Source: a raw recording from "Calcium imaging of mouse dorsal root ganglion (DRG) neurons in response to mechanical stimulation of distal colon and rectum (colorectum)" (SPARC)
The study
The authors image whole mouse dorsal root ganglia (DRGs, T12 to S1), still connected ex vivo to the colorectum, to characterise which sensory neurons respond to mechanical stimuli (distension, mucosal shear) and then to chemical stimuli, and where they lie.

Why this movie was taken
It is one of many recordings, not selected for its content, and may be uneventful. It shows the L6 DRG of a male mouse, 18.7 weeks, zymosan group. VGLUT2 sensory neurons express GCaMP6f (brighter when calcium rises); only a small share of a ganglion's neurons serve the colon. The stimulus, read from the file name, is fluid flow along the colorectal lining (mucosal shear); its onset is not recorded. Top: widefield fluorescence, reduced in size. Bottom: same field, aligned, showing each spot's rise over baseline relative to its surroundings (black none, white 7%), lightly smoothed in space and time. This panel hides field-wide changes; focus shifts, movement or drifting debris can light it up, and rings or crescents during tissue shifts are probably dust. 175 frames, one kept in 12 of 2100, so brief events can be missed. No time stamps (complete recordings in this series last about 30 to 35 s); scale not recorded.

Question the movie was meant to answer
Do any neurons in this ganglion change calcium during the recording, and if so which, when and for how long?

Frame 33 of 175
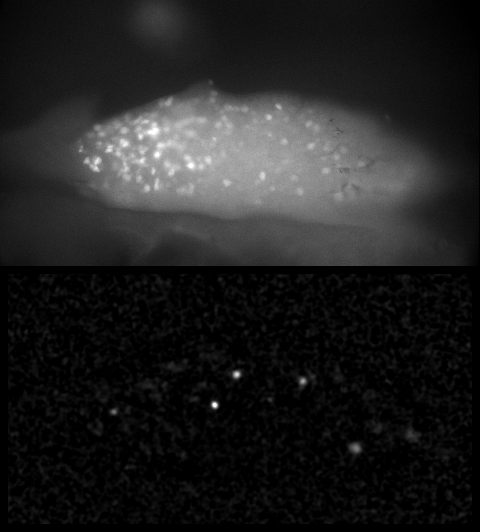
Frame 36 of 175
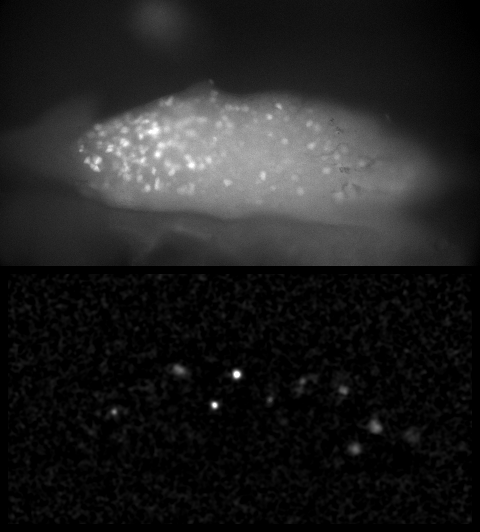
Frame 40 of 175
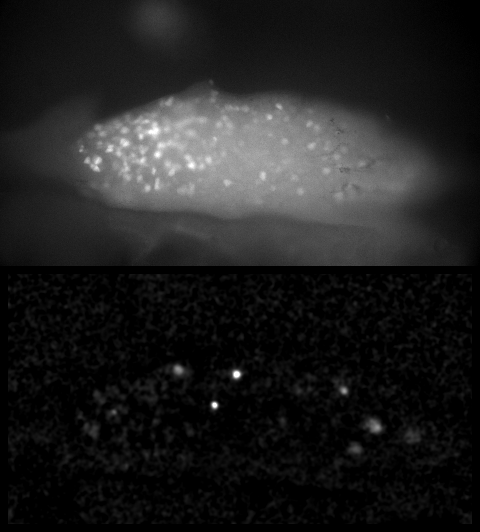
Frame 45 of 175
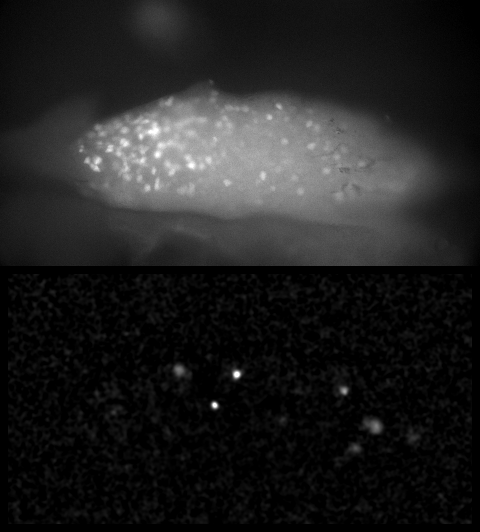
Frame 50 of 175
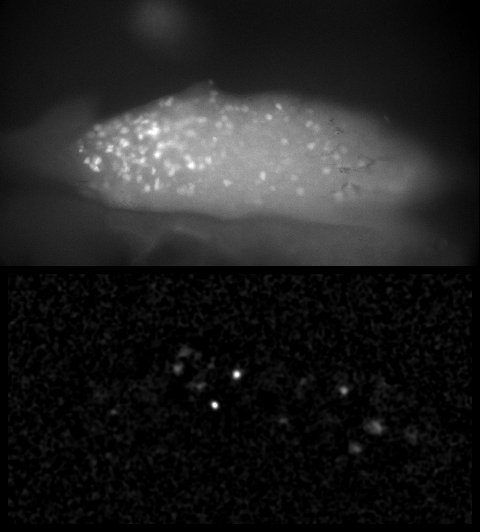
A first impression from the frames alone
One neuron's calcium switches on with ganglion movement and clears after it stops. Frames show no signal through 30, a compact spot at 33, a strong one at 35-36, elevation with dips but no clear return to baseline until movement ends, then near-loss by 150-155. Earlier notes place the start and end of movement within about a second of these changes. It is known that slowly adapting colorectal afferents fire throughout a mechanical stimulus and that GCaMP6f sums trains into plateaus. I infer a slowly adapting shear response. Flow onset is not recorded, so the movement is only a proxy. The same place was noted to respond in a distension recording, which would suggest an afferent sensitive to both stretch and shear.

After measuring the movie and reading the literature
A gut neuron with sustained then brief responses
One spot the size of a sensory nerve cell stays active through most of a fluid-flow stimulus and all four stretch steps of the gut in one pair of recordings, but gives only brief blips in a second pair made at another focus, which could be one changeable cell or two overlapping ones.

What cannot be tested comes first. Flow onset, pressure, a no-flow run and a sham movement are all missing, so shear as the cause is untested; and in the one repeat flow recording the sustained response was absent.

The event itself is real. In this movie one soma-sized spot, invisible at rest between two neighbours, brightens from frame 32 to about 15% over its surroundings within four frames and stays raised while the ganglion jitters. At 150 inactive sites the trace never spans more than 3.1%. Regressors for movement and focus do fit much of its time course (57-80%), because they share the stimulus timing; the compact shape and the control sites are what exclude an artefact. The first reading needs two changes: the signal nearly clears by 136 and rises again to 11% at 143, and it then decays slowly, still detectable to 170.

In the Lyr1 distension recording the same spot gives plateaus at 4 of 4 pressure steps, although it is also active before the first. By the authors' rule, response to flow and to all four pressures is muscular-mucosal, a known class. Flow could act through pressure; that is open.

The Lyr2 recordings differ. During flow there are 8 separate rises, 7 inside the movement window where 65% are expected (p = 0.16), so locking to flow is not shown; the spot is above half-maximum for 15% of the window rather than 90%. During distension, bursts coincide with 4 of 4 step onsets and 0 of 4 offsets, with two more mid-step (circular-shift p 0.006-0.040 over the windows tried, post hoc). Another spot is sustained through 88% of the Lyr2 flow window, so the stimulus was delivered.

One cell changing form, or two cells stacked? Spot centres agree within each layer but differ by 0.3 px between layers, beyond bootstrap error though perhaps within registration error, and several spots appear in one layer only. I therefore put two stacked cells at about 30%. Nor is the change general: of 5 spots sustained in the main flow, 3 become brief in Lyr2, 1 disappears and 1 becomes more sustained; for distension only this spot is clearly reduced to onsets.

The class is described in PMC7991386 (opened in passages). What is left as new is one spot with two response forms, n = 1, order of recordings unknown. Repeating both stimuli at one focal plane, with valve and pressure logged, would decide it.

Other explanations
1. Movement or focus artefact: under 5%. Compact spot; control sites reach at most 3.1%. Against this dismissal: nuisance regressors fit 57-80% of variance.
2. Spontaneous burst matching flow by chance: about 10-15%. For: this soma is active before stimuli in 2 of 4 recordings; Lyr2 flow locking p = 0.16; other spots change with no relation to the window (x214, x113, x143). Against: 4 of 4 distension steps followed in each of 2 recordings.
3. Pressure, not shear: about 45%, compatible with the best explanation. Flow comes from hydrostatic columns. Cannot be tested here.
4. Late rise at 137-144 as off-response: about 40%; contraction or valve closure equally possible; 1 event.
5. Lyr1/Lyr2 difference from two stacked cells: about 30%, raised after the check. Centres agree within a layer (x 236.53 and 236.57; 236.25 and 236.24) but differ by 0.3 px between layers, more than the bootstrap SD of 0.01-0.07 px; cross-layer registration on blurred tissue may be off by that much. Several spots show in one layer only (x214 in Lyr1; x212, x271, x124 in Lyr2), so focus does select cells.
6. Defocus diluting one cell: about 5-10%; sigma 1.89-2.02 px in all four, and dilution scales a trace without breaking it up.
7. Stimulus missing in Lyr2: under 5%; x270,y135 is sustained for 88% of the Lyr2 window.

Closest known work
Nearest: PMC7991386 (opened, passages): same preparation and muscular-mucosal class. Left as new: only the form comparison of one spot across four recordings.
PMC6513768 (opened, passages): 791 colorectal neurons, L6 18.4% muscular-mucosal, several focal planes 50 µm apart, stimuli called reproducible; no change of response form found in the passages read.
PMC5117853 (opened, passages): skin afferents with GCaMP3, stable at 30-min repeats, 22% up and 27% down after inflammatory soup. Same: identified neurons across repeats. Differs: skin, amplitude rather than form, known drug.
PMC13254814 (opened, passages): bladder classes; no match for switching found.

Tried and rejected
Simultaneous two-camera planes: rejected, movement times and traces differ. Regressors as decisive: too collinear. Panel clearing at 150 and uniqueness of the cell: rejected. Flow locking in Lyr2: tested, p = 0.16, not shown. Onset locking in Lyr2 distension: robust to window (1.5-4 frames) and to merging bursts, circular-shift p 0.006-0.040, but post hoc, and events and windows were chosen by eye on one cell. Earlier statement that centres rule out two cells: withdrawn. Firing rate from plateau height: not attempted.

